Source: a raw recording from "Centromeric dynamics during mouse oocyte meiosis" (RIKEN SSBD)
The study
The collection holds confocal time-lapses of mouse oocytes in meiosis, made to study SUMO, PIAS ligases, Sgo2 and PP2A at centromeres, and centromeric cohesion.

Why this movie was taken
It is one of several similar recordings of oocytes expressing mNeonGreen-PIAS1(dn), the dominant-negative C350S form of this SUMO ligase; other movies in the record show mNeonGreen-CENP-C. Nobody chose it for what it shows, so it may be uneventful. Green is the PIAS1(dn) fusion; magenta is H2B-mCherry (chromosomes). There is one fluorescence panel and no transmitted light. Each frame is a maximum projection of 10 planes 2.7 µm apart, so objects at different depths overlap and anything outside the stack is missed. The field is 30 µm wide (0.068 µm per pixel). There are 45 frames, about 20.1 min apart, from 0 to 882.5 min. The meiotic stage at the first frame is not recorded. Whole-field jumps are probably the microscope re-centring on the chromosomes. Images are smoothed, gamma 0.8, with fixed contrast per channel; bleaching is uncorrected, and a weak channel may be mostly background.

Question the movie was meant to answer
In an oocyte expressing PIAS1(dn), where is the fusion protein, and how do the chromosomes behave over time?

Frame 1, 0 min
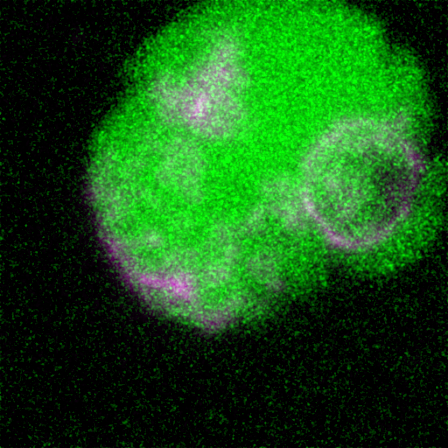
This is a fully grown mouse oocyte arrested in prophase I, with its germinal vesicle, the large nucleus, intact. PIAS1(dn) fills a rounded compartment roughly 23 µm across and is near background outside it. An oocyte is about 75-80 µm wide, so the dark surroundings are probably cytoplasm, and the fusion has been imported and kept in the nucleus.

H2B marks chromatin that is still decondensed: diffuse patches, denser clumps against the nuclear edge, and a rim around a sphere of about 8 µm. That sphere is most likely the nucleolus, where PIAS1(dn) is weaker; some signal over it may come from nucleoplasm above or below in the projection. A chromatin rim around the nucleolus is typical of oocytes competent to resume meiosis, although the complete configuration cannot be judged here. PIAS1(dn) shows no clear enrichment on chromatin.

In normal meiosis I, the envelope breaks down, bivalents condense and align on a spindle, then homologues separate while Sgo2-PP2A protects centromeric cohesin, keeping sister chromatids paired until meiosis II. PIAS ligases promote SUMO attachment to target proteins. The C350S mutant should compete with the active enzyme, so the experiment asks where it goes and whether chromosomes still behave normally.

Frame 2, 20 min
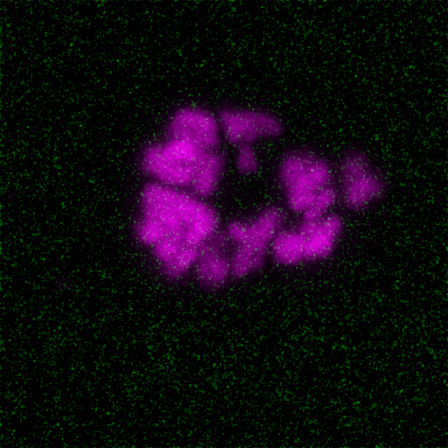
The oocyte has resumed meiosis: the germinal vesicle has broken down and the chromatin has condensed into compact bivalents. H2B, previously diffuse, is now bright in about ten blocks and clusters, some probably holding several of the 20 expected bivalents. The rim around the nucleolus is gone, consistent with nucleolar disassembly. Cdk1-cyclin B normally drives all three changes.

PIAS1(dn) has fallen to near background everywhere. A nucleus about 23 µm across is only some 3% of the oocyte's volume, so release into the cytoplasm alone would dilute the fusion 30-40-fold; degradation is possible but not needed. No enrichment on chromosomes or at centromeres is visible, though a weak bound pool could be lost in noise.

The chromosomes loosely surround a gap, perhaps around early spindle microtubules, which are unlabelled. Breakdown and this much condensation within 20 min is brisk but need not hide a pause in recording: another PIAS1(dn) oocyte of this set passes from an intact nucleus to condensed clusters between consecutive frames.

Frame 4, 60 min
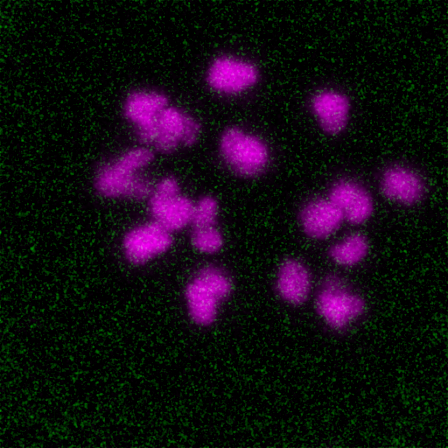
The bivalents are coming apart from one another and moving outward, as expected for early prometaphase I. H2B resolves at least fifteen compact bodies, mostly 2-3.5 µm long, where there were large clusters; touching ones probably account for the rest of the 20 bivalents. The whole group has spread from roughly 17 × 12 µm to 22 × 19 µm. The ring widened first while one side stayed clumped, and that side then broke up too.

In other mouse oocytes, a ball of microtubules assembles among the chromosomes and pushes them to its surface, partly through motors on their arms, before the spindle becomes bipolar. The widening gap supports the earlier guess of such a ball, although microtubules are unlabelled. The body lying over the gap may sit on the upper or lower surface in this projection.

PIAS1(dn) remains a barely detectable haze with no chromosomal enrichment. Losing active PIAS1, if the mutant works, has not visibly blocked condensation or individualisation here.

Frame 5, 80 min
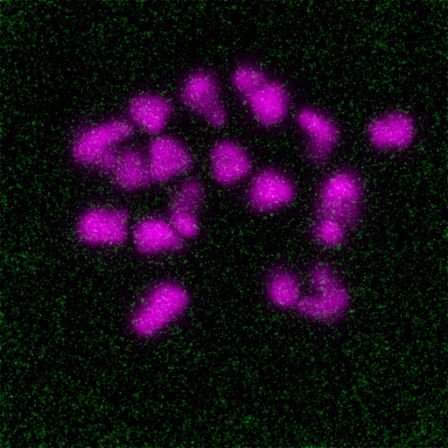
The bivalents are still in prometaphase I, but they are now rearranging rather than spreading further. The group covers about 23 × 18.5 µm, little changed from 60 min, so the outward movement has levelled off in this projection. The clumped side has loosened, and H2B now resolves about 16-18 bodies, close to the 20 bivalents expected. Most lie around an open centre and two lie over it, as expected if they sit on the surface of a microtubule ball, which remains unlabelled.

Several bivalents now show more shape: one is bent like a V, and others have two lobes or a fainter tail. Homologues held together by chiasmata can look like this, but tilt and overlap could also produce it, so it does not prove that kinetochores are pulling. No plate or shared axis has formed, giving no sign of bipolar alignment.

PIAS1(dn) remains a faint haze without visible enrichment on chromosomes.

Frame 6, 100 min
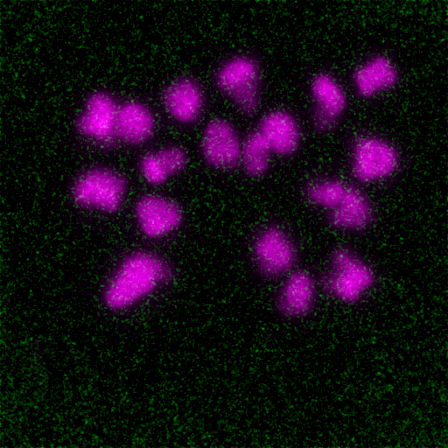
The bivalents are still being moved individually in prometaphase I, and the group is no longer growing. It spans about 22 × 18 µm, nearly the same as at 80 min, while H2B now resolves roughly 17-19 bodies because the last crowded side has loosened. The bodies that lay over the open centre appear to have shifted toward the ring, leaving a gap at least 5 µm wide. That fits chromosomes sliding over the surface of a microtubule ball, though at 20 min intervals individual bivalents cannot all be matched.

Many bivalents now look rounder. The V-shaped one has become a compact triangle, which suggests that it turned or flexed and was not held under steady tension. In other mouse oocytes, bivalents collect into a belt around the forming spindle before aligning; this ring could be an early stage, but no plate or shared axis is visible.

PIAS1(dn) remains near background, with no enrichment on chromosomes. The haze may be slightly weaker among them than in the surrounding cytoplasm, but autofluorescence could explain that.

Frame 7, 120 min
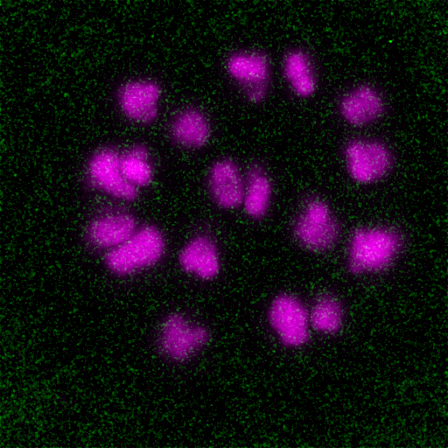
The bivalents are still being shuffled in prometaphase I, and the group has become rounder: it now spans about 21 × 21 µm, compared with 22 × 18 µm at 100 min. H2B resolves about 18 bodies. Two lie side by side near the middle of the group, so the centre that looked open at 100 min has not stayed clear. They may be the pair that was beside the gap, shifted by about 2-3 µm, but their identity is uncertain.

This fits chromosomes scattered over a roughly spherical surface, probably the unlabelled microtubule ball, better than the early belt I suggested at 100 min. Tilting of the whole group could also round its outline in projection. Neighbours pair up or separate around the edge, and the long axes of the elongated bivalents point in different directions, giving no sign of shared bipolar tension or a plate.

PIAS1(dn) remains near background, with no enrichment on chromosomes.

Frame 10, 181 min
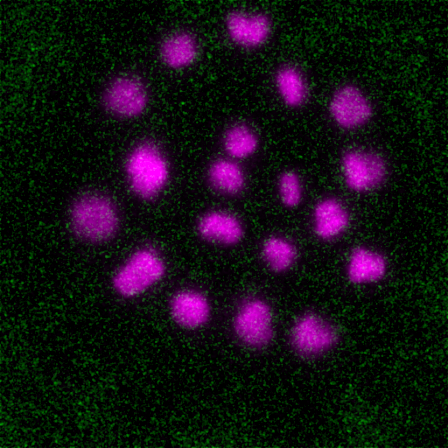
The bivalents are still in prometaphase I and have become almost fully individualised. H2B now resolves 19 bodies, up from about 18; the brightest may hold two, which would account for all 20 bivalents. A two-lobed central body at 160 min is probably now the two neighbouring bodies there. They could instead be homologues coming apart, but a total not exceeding 20 gives no sign of widespread early separation.

The group's outline fluctuated between about 19 and 23 µm without steady growth. Bivalents crowded along one side at 160 min have since dispersed, and six now lie inside an outer set of 13. This further supports chromosomes scattered over a roughly spherical, unlabelled microtubule ball, rather than a belt. No plate or common long axis has formed. Normal mouse oocytes take 3-4 hours after envelope breakdown to build a bipolar spindle (PMC6168559), so this need not mean a PIAS1(dn)-induced delay.

PIAS1(dn) shows no chromosomal enrichment, but its cytoplasmic haze, though faint, has roughly doubled since 20 min. H2B on the bivalents has brightened much less, so the oocyte is probably making new fusion protein that, with no nucleus to import it, stays cytoplasmic.

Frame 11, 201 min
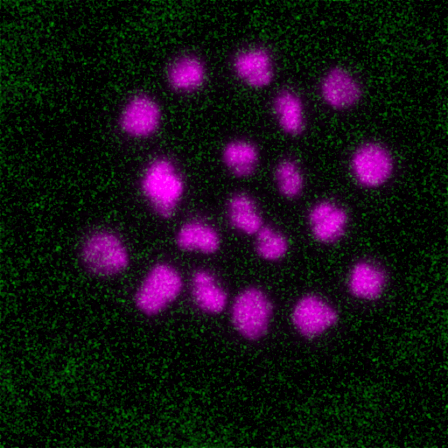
The bivalents are still in prometaphase I, but they are keeping their relative places better, and the group has drawn in along one axis, from about 21 × 23 to 21 × 20 µm. That stays within the earlier fluctuation, so it is not yet congression. H2B still resolves 19 bodies, most of which can be matched to the previous frame.

The clearest rearrangement is in the centre. The two close neighbours have moved from about 2.5 to 4 µm apart, and one now touches a different body. Such partner changes suit independent bivalents, though the images cannot exclude early homologue separation. The brightest body has grown a fainter tail, supporting the idea that it holds two overlapping bivalents.

Several elongated bivalents lean the same way, but others lie across them and many outer ones look round, so shared bipolar tension is not established.

PIAS1(dn) shows no chromosomal enrichment. The haze is again weaker among the chromosomes than outside, perhaps because microtubules exclude autofluorescent organelles there.

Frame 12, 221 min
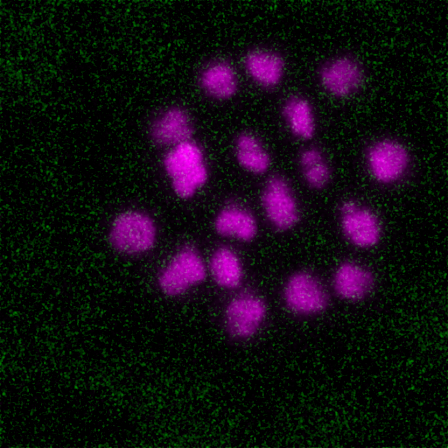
The bivalents are still moving individually in prometaphase I, but more of the elongated ones now lie roughly parallel. Two bivalents that looked compact at 201 min, one inside the group and one on its flank, have lengthened to match the lean of about four others. That could be the first sign of kinetochores being pulled along a common axis. However, the body beside the central one and one on the outer edge still lie across it, most outer bivalents look round, and there is no plate, so bipolar attachment remains unproven. Tilting alone could change these outlines.

H2B resolves 18 bodies, down from 19: the two touching in the centre have probably overlapped into one body about 3.5 µm long. This looks like crowding, with no sign of homologues separating. The brightest body, now stepped in outline, has met a neighbour that was about 5 µm away. The group spans about 20 × 19.5 µm, hardly smaller.

PIAS1(dn) remains a faint haze without chromosomal enrichment.

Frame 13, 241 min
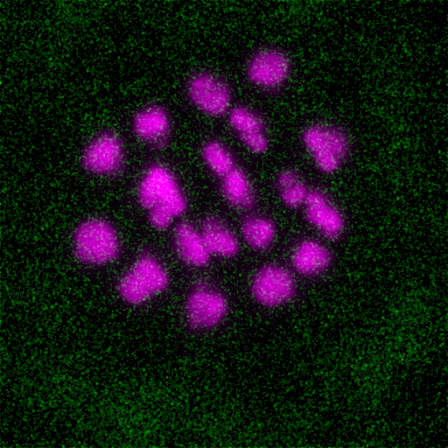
The bivalents are probably coming under bipolar tension along a shared axis. About nine of the 19 bodies H2B now resolves are elongated with nearly the same lean, up from about six at 221 min. The one beside the central body, which lay across this direction, has swung into line; one on the outer edge still lies across it. Two of the aligned bodies have two lobes end to end, as expected if the kinetochores of paired homologues are pulled apart while chiasmata hold them. The axes and several outer bivalents have turned the same way, by roughly 10°, so the forming spindle itself may be rotating or tilting.

The 3.5 µm central body has probably separated into two, supporting overlapping bivalents. The group has shortened more along the shared axis, from about 18.5 to 16.5 µm, than across it, from about 20.5 to 19.5 µm. That could be the first move toward the spindle equator, but many outer bivalents look round and no plate has formed.

PIAS1(dn) shows no enrichment on chromosomes. Its haze, weaker among them than outside, is now about three times as bright as at 20 min, as continued synthesis would produce.

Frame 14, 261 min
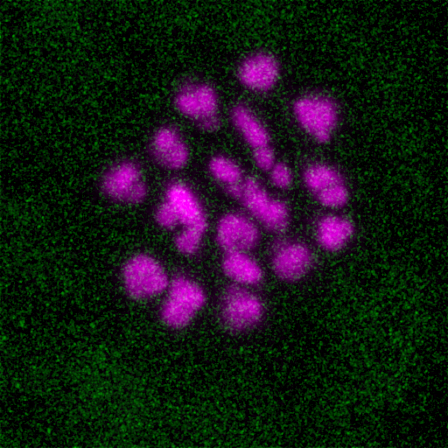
The forming spindle is probably turning and carrying its bivalents with it. Most outer bivalents can be matched to the previous frame and have moved 1-2.5 µm around the group in the same direction, roughly 15° of rotation, while the inner, elongated ones have turned the same way by roughly 10°. This supports the rotation suggested at 241 min, although the whole oocyte could also be rolling. Keeping their relative places suggests that the bivalents are now held in a common structure.

The group is about 16 µm long along the shared axis and 18.5 µm across it, still shortening slightly, but no plate has formed. H2B resolves 18 bodies: two central bivalents probably overlap in one aligned body about 4 µm long, and the brightest has opened into a hook, as expected of overlapping bivalents. A small body of about 1.4 µm lies in line with a long, tailed bivalent. It could be a tilted bivalent or the lobe of a stretched one; separated homologues cannot be excluded.

PIAS1(dn) shows no chromosomal enrichment.

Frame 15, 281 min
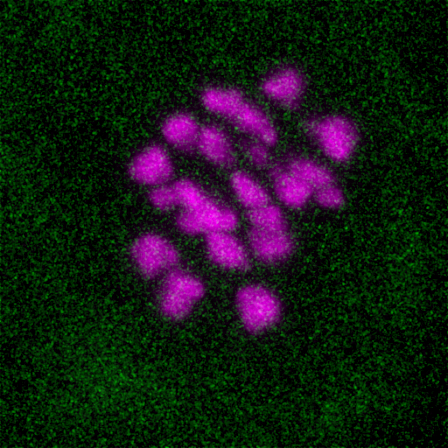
The bivalents are being drawn closer together along their shared axis, as partial congression would do. The group has shortened along that axis to about 14.5 µm, from 18.5 µm at 221 min, but remains about 18 µm across. Two or three bivalents that stood apart on one flank have probably moved inward beside the elongated ones. H2B now resolves only about 14-15 bodies, several of them clusters. A nearly 6 µm body is probably two bivalents touching end to end, so the lower count suggests crowding and overlap.

Aligned bivalents fit pulling on their kinetochores toward opposite poles, and the anisotropic shortening fits movement toward a future equator; tilting could contribute. It is still far too broad to be a plate. The rotation seen at 261 min has not continued: most outer bivalents have moved back by roughly 5-10°, while the inner axis did not follow them. The small body may be the fainter spot now beside the long pair, but its identity is uncertain.

PIAS1(dn) still shows no chromosomal enrichment.

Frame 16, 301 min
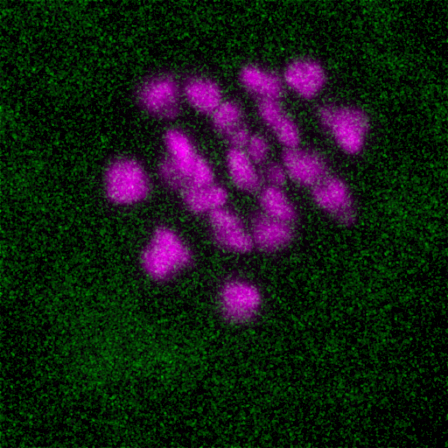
The forming spindle has probably turned back, carrying the bivalents with it, but it is not yet gathering them into a plate. The outer bivalents and the shared axis of the inner, elongated ones have both rotated by roughly 12-15°, opposite to the turn at 261 min. Round bivalents on one flank moved most, some by up to about 5 µm if matched correctly, while those opposite moved little. Such rocking suits a spindle that is not firmly anchored; slippage along it, tilting seen in projection or rolling of the oocyte could also contribute.

The shortening along the shared axis has partly reversed: the outermost bivalents are again about 17 µm apart in that direction and 18 µm across, so the partial congression of 281 min was not stable. H2B now resolves about 19 bodies, and the 6 µm one has opened into two end to end, confirming crowding. Two or three fainter spots lie among the aligned bivalents. They may be tilted bivalents or ends of stretched ones; early homologue separation cannot be excluded.

PIAS1(dn) still shows no chromosomal enrichment.

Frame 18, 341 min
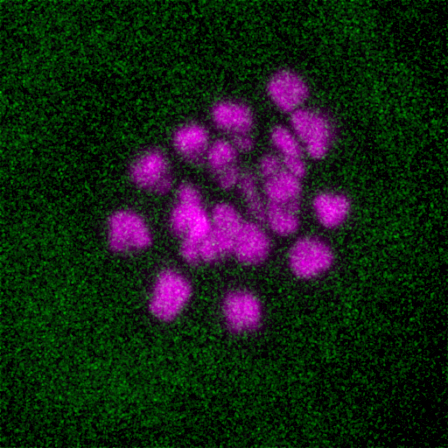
The bivalents are still in prometaphase I, and the alignment I read as bipolar tension is becoming less evident. About nine leaned the same way at 241 min, but now only three or four clearly do. Roughly ten compact, mostly round bodies surround an inner group that overlaps more. If the spindle axis is tilting toward the line of sight, stretched bivalents would look round and overlap like this; kinetochores letting go and re-attaching, common in oocyte prometaphase, would also fit. The projection cannot separate these.

The group has drawn in again along the direction of the earlier shared axis, from about 17.5 µm at 321 min to 15 µm, and is about 17 µm across, partly because one outer bivalent moved about 3 µm inward relative to its neighbours. A tilting spindle would foreshorten the group in just this direction. No plate has formed more than five hours after envelope breakdown. This may be slow, but one oocyte cannot show that PIAS1(dn) is the cause.

H2B resolves about 18-19 bodies, giving no sign of widespread homologue separation. PIAS1(dn) still shows no chromosomal enrichment, although its cytoplasmic haze keeps rising.

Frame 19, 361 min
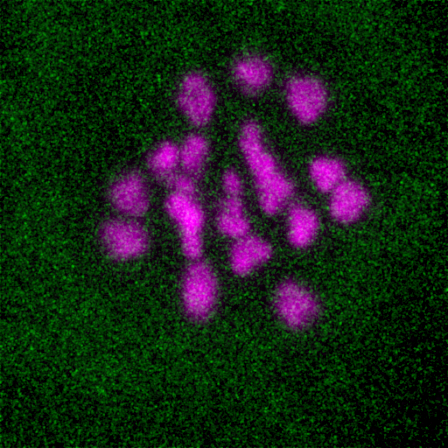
The bivalents are still in prometaphase I, but the alignment that faded at 341 min has returned, so it was not permanently lost. The inner bivalents, which overlapped then, now form three nearly parallel columns, 4.5-6.5 µm long. The longest probably holds two or more bivalents end to end or overlapping. Such quick recovery by several bivalents favours a tilt or overlap at 341 min over widespread release of kinetochores, though rapid re-attachment remains possible.

The ten outer bivalents can tentatively be matched one to one, and nearly all have circled the same way, by roughly 2-4 µm, while the inner axis has hardly turned. That weakens my simple picture of one rigid spindle rotating; outer bivalents may slide around it, or the structure may be turning in depth.

The group has lengthened again along the shared axis, from about 15 to 18.5 µm, and is about 18 µm across. This supports a tilt that had foreshortened it at 341 min, though unstable congression would look similar. H2B resolves about 16-17 bodies; the lower count suggests overlap. PIAS1(dn) still shows no chromosomal enrichment.

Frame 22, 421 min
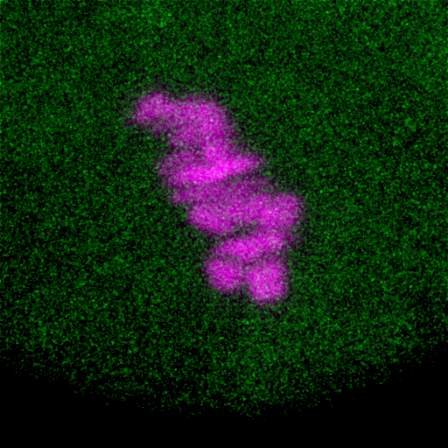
The bivalents have congressed into a ragged metaphase I-like plate, so a working bipolar spindle has most likely formed. The group shortened along the bivalents' shared axis from about 18.5 µm to 16, then 13.5, then 6-7 µm, while narrowing much less across it, from about 18 to 16 µm. Most now lie side by side across the plate, stretched as expected when homologous kinetochores are pulled toward opposite poles and chiasmata resist. Part of the narrowing could come from the plate turning edge-on.

The shared axis has also swung by roughly 90-100°, mostly after 381 min, so the steady inner axis I reported at 361 min did not last. The spindle or the whole oocyte may have turned.

The oocyte's edge is now visible about 7 µm from the plate's near end, possibly from migration or rolling. The spindle axis runs roughly parallel to this edge.

Overlap prevents counting all 20 bivalents, but there is no sign of anaphase. PIAS1(dn) shows no chromosomal enrichment. Its haze, now about five times as bright as at 20 min, stops at the cell edge, so it comes from cytoplasm. H2B has not brightened alongside it, so new synthesis explains the rise better than shallower imaging.

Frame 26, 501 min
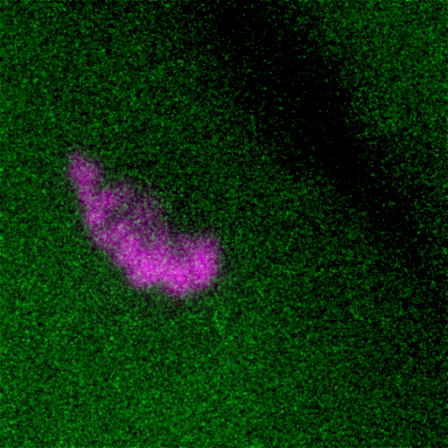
The oocyte has gone through anaphase I and is dividing. The plate loosened from 6-7 to about 12 µm along the spindle axis by 441 min. By 461 min H2B resolved about 25 smaller, dimmer bodies; exceeding 20 means that homologues had begun to separate. By 481 min two sets lay more than 20 µm apart, with no lagging chromosome visible between them. Separase cleaving cohesin on the arms normally releases the homologues.

Cytokinesis began in the same interval. The cell edge, smoothly convex at 461 min, was indented between the sets at 481 min, and a band with about 40% less haze ran inward midway between them, probably the furrow. By 501 min a nearly haze-free cleft lies about 9 µm from the set still in view, now a crescent about 13 µm long. The spindle had lain parallel to the edge. In other mouse oocytes a spindle that divides so without protruding is cut midway, giving two nearly equal cells (PMC6168559), so this polar body may be large. The extensive cytoplasm here suggests, but does not prove, that this is the oocyte's set.

Segregation just over 7 hours after breakdown is within the normal 7-9 hours (PMC6168559), so PIAS1(dn) blocked neither congression nor homologue separation. Crowding hides whether sister chromatids remain paired. PIAS1(dn) still shows no chromosomal enrichment.

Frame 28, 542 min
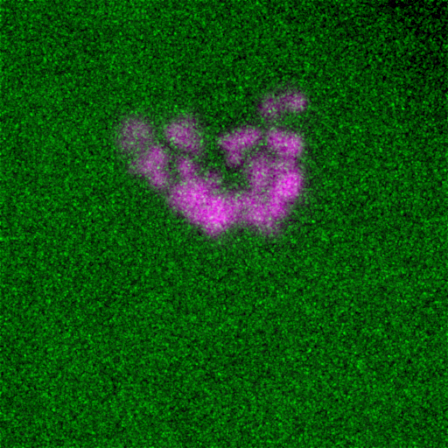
The oocyte's chromosome set is opening out after anaphase I, probably as the cell passes from telophase I into prometaphase II. H2B first changed from a packed crescent to a ring about 11 × 9.5 µm with one or two bodies inside, then to a looser U about 13 × 10 µm. A ring fits chromosomes spaced around the spindle axis and seen more face-on, so part of this change is probably rotation. The later gaps look like real dispersal: about seven or eight bodies now stand apart, while the U's base stays crowded.

Two of these bodies have paired lobes. They could be dyads with sister chromatids still joined, neighbouring dyads or separated sisters, so centromeric cohesion cannot be judged.

PIAS1(dn) was nuclear before breakdown, yet it has not gathered around the chromosomes, which stay condensed. This suggests no nucleus has re-formed, as expected between the two divisions. The haze around them has risen by about half since 501 min, continuing the climb that began in prometaphase I. H2B is no brighter, so shallower imaging alone is unlikely and continued synthesis probable, though the receding cleft also leaves more cytoplasm in the stack. Broad cytoplasm around the set fits its being the oocyte's.

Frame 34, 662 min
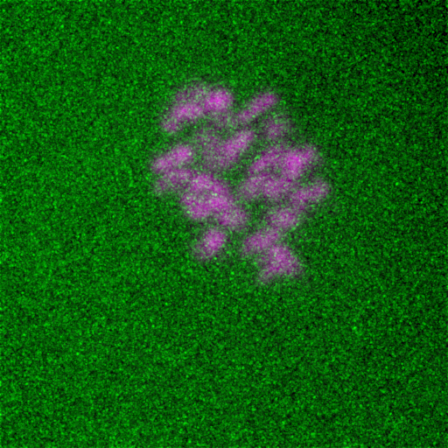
The oocyte is probably building a meiosis II spindle and bringing its dyads under tension. They first spread into an open ring about 14 × 13 µm, then regrouped between 562 and 602 min; several now stretch nearly parallel, supporting prometaphase II. Known biology would have sister kinetochores pulled toward opposite poles while centromeric cohesin, protected by Sgo2-PP2A, holds them together.

The shared axis turned by roughly 20-30° after 642 min, so the spindle or oocyte may have rotated. The dyads remain scattered over about 12-14 µm, leaving no compact metaphase II plate. One body stood about 5 µm apart at 582 min and was not isolated by 602 min; it probably rejoined, though it may have left the stack.

H2B resolves roughly 17-20 bodies, close to 20 dyads, with no sign of widespread sister separation. Overlap could hide single chromatids, however. PIAS1(dn) remains cytoplasmic, without chromosomal enrichment.

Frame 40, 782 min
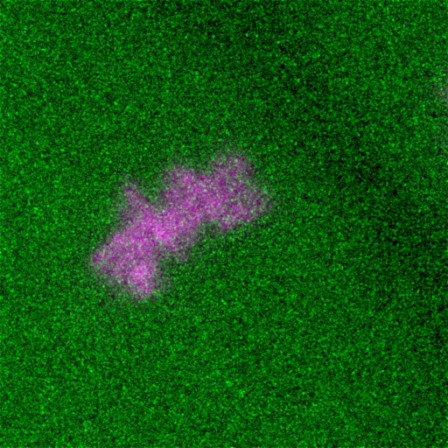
The oocyte has gathered its dyads into a ragged metaphase II-like plate, so a bipolar meiosis II spindle has probably formed. The shared axis of the dyads swung by about 50-60° by 682 min. The group then shortened along the new axis from about 10 µm to 7-8, then 4-5 by 742 min, while staying 12-14 µm across, with part of this perhaps from turning edge-on. One dyad standing apart at 722 min was no longer separate at 742 min.

The plate then persisted for 40 min without splitting, consistent with the start of the normal metaphase II arrest, though it has become less even and a dyad protrudes from one face. Balanced pulling needs joined sisters, so a plate suggests that most kept centromeric cohesion despite PIAS1(dn). Overlap prevents counting, so some single chromatids cannot be excluded.

Faint H2B now appears at the field edge, about 19 µm away beyond a zone of weaker haze, probably the polar body's chromosomes. PIAS1(dn) still shows no chromosomal enrichment.

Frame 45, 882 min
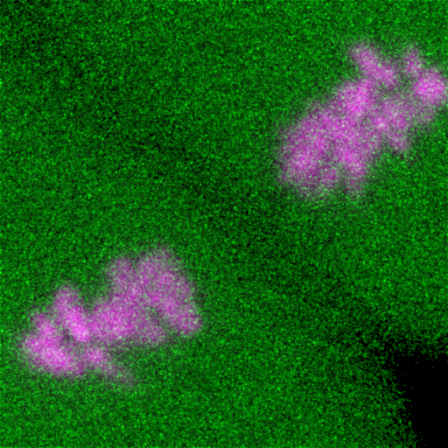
Both products of meiosis I now hold individualised, condensed chromosomes in plate-like groups. The tracked set's plate has lasted about 140 min without anaphase II, consistent with metaphase II arrest. It was about 12 × 4-5 µm at 862 min, then loosened slightly to 5-6 µm with one dyad protruding, too late to call a trend. Balanced pulling suggests that most sisters remain joined, although overlap still prevents a count.

The second set, about 21 µm away, confirms the H2B glimpsed at 782 min. It was scattered, then gathered into a looser band about 13 × 7 µm, so its cell probably has a spindle too. Both plates lie across the weaker-haze cleft, so their spindles probably run along it, as expected beneath the cortex.

Broad cytoplasm surrounds this set too, with a haze nearly as bright as around the tracked set. In another PIAS1(dn) oocyte of this set the polar body is much dimmer than the oocyte. A large polar body from a nearly equal division would explain both the cytoplasm and the second spindle, and makes my assignment of the tracked set to the oocyte less secure. The cleft is now only about a quarter dimmer than its surroundings, probably because the two cells overlap in projection, though incomplete separation is possible.

PIAS1(dn) stays cytoplasmic on both sides, without visible chromosomal enrichment. Its haze has reached nearly half the apparent brightness of the original nucleus. Meiosis I was completed, but one oocyte leaves subtle effects open.

